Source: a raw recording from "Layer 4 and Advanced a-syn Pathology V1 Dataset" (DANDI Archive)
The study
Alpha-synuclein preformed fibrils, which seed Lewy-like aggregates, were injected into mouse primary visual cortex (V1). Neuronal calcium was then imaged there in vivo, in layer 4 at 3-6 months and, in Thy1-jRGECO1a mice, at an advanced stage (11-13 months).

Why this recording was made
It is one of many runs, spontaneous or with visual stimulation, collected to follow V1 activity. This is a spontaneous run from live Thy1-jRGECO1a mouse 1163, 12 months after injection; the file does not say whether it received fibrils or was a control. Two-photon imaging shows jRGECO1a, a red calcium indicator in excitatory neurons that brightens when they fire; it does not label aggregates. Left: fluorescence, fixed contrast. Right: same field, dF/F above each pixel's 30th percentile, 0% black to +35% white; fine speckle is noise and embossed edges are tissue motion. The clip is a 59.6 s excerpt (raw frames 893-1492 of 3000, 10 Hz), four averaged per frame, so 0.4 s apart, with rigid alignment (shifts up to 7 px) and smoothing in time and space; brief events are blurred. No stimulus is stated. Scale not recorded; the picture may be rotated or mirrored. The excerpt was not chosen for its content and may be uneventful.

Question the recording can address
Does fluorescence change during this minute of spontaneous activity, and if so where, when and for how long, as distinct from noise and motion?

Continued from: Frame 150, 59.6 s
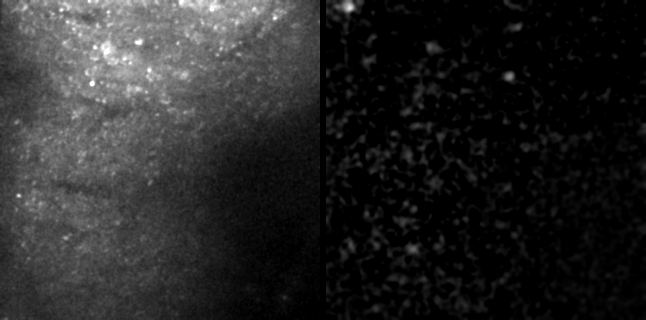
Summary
In this aged visual cortex, excitatory neurons carry jRGECO1a, which brightens as spikes admit calcium and fades as calcium is cleared. With no stated stimulus, ongoing cortical and thalamic input and arousal probably drive the firing. Two patterns alternate. Scattered probable somata burst briefly, several of them more than once at the same place; the strongest lasts from about 7.6 to 8.8 s, overlapped by at least two others. In between, a group rises almost together: an elongated site, a compact site bordering the dim area and a soma at the lower field edge are all raised at about 1.6-4 s, 11.2-12 s, 21.2-22 s, 34.4-37.6 s and 51.2-56 s, and two of them again at 40 s. Most signals fade within a second or two, but some last longer: one site is raised from about 45 to 50 s and the bordering site from 51.2 to 56 s, probably through repeated spiking. The neuropil repeatedly brightens and dims, mostly by a few percent, with rises above 10% at 34.4-34.8 and 51.2 s. After 56.8 s most sites are quiet, and only weak local activity follows.

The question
The movie answers largely yes for local signals. Compact sites scattered across the visible cortex rise for roughly 0.4 to 2 s, occasionally 4 s or more. They keep their places, brighten in the fluorescence view and often outlast the surrounding signal, so they are probably real calcium events. The broad swings divide into two kinds. In most, including the falls at 9.2 and 29.6 s and the onset at 34.4 s, the bright puncta keep their contrast and place, so shared neuropil activity is the better explanation. At 34.8-37.2 s and 51.2-52.0 s the puncta lose up to a third and a quarter of their contrast, so depth shifts are mixed in; smaller softening occurs near 21-22 and 26 s. The dim area gives no usable answer. The effect of fibrils cannot be judged, because treatment is unknown.

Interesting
1. The elongated, bordering and lower-edge sites may belong to a recurring ensemble. They rise together in five episodes, their traces correlate at about 0.7 after the local surround is subtracted, and no time-shifted pairing matches this, even with the two blurred episodes left out. Confidence that they coincide is fairly high; that they share a circuit, rather than one field-wide drive, is a guess. Traces from the full 3000 frames would test this.

2. Only some clustered bursts coincide with depth shifts: those at 34.8-37.2 and 51.2-52.0 s strongly, that at 21.2 s modestly, and those at 1.6, 8.4 and 11.2 s hardly at all. In the 34.4 s case the brightening comes before the blur. The mouse may be moving or aroused, but in other work locomotion raises V1 responses to gratings while its effect on baseline firing is mixed [PMC5883328], and in darkness most excitatory neurons do not respond to it [PMC5030095]. Recording running and pupil size alongside a calcium-insensitive fluorophore would separate these.

3. Many bright puncta stay in place throughout, yet their brightness above the surround changes by only a few percent during most neuropil swings. They may be jRGECO1a in lysosomes, reported in V1 as bright, poorly responsive, LAMP-1-positive puncta [PMC4846379] and also in Thy1-jRGECO1a mice [PMC6181368], or age-related lipofuscin. Confidence that they are largely inactive is moderate; their identity here is a guess. LAMP1 staining, emission spectra and age-matched mice without the indicator would distinguish them.

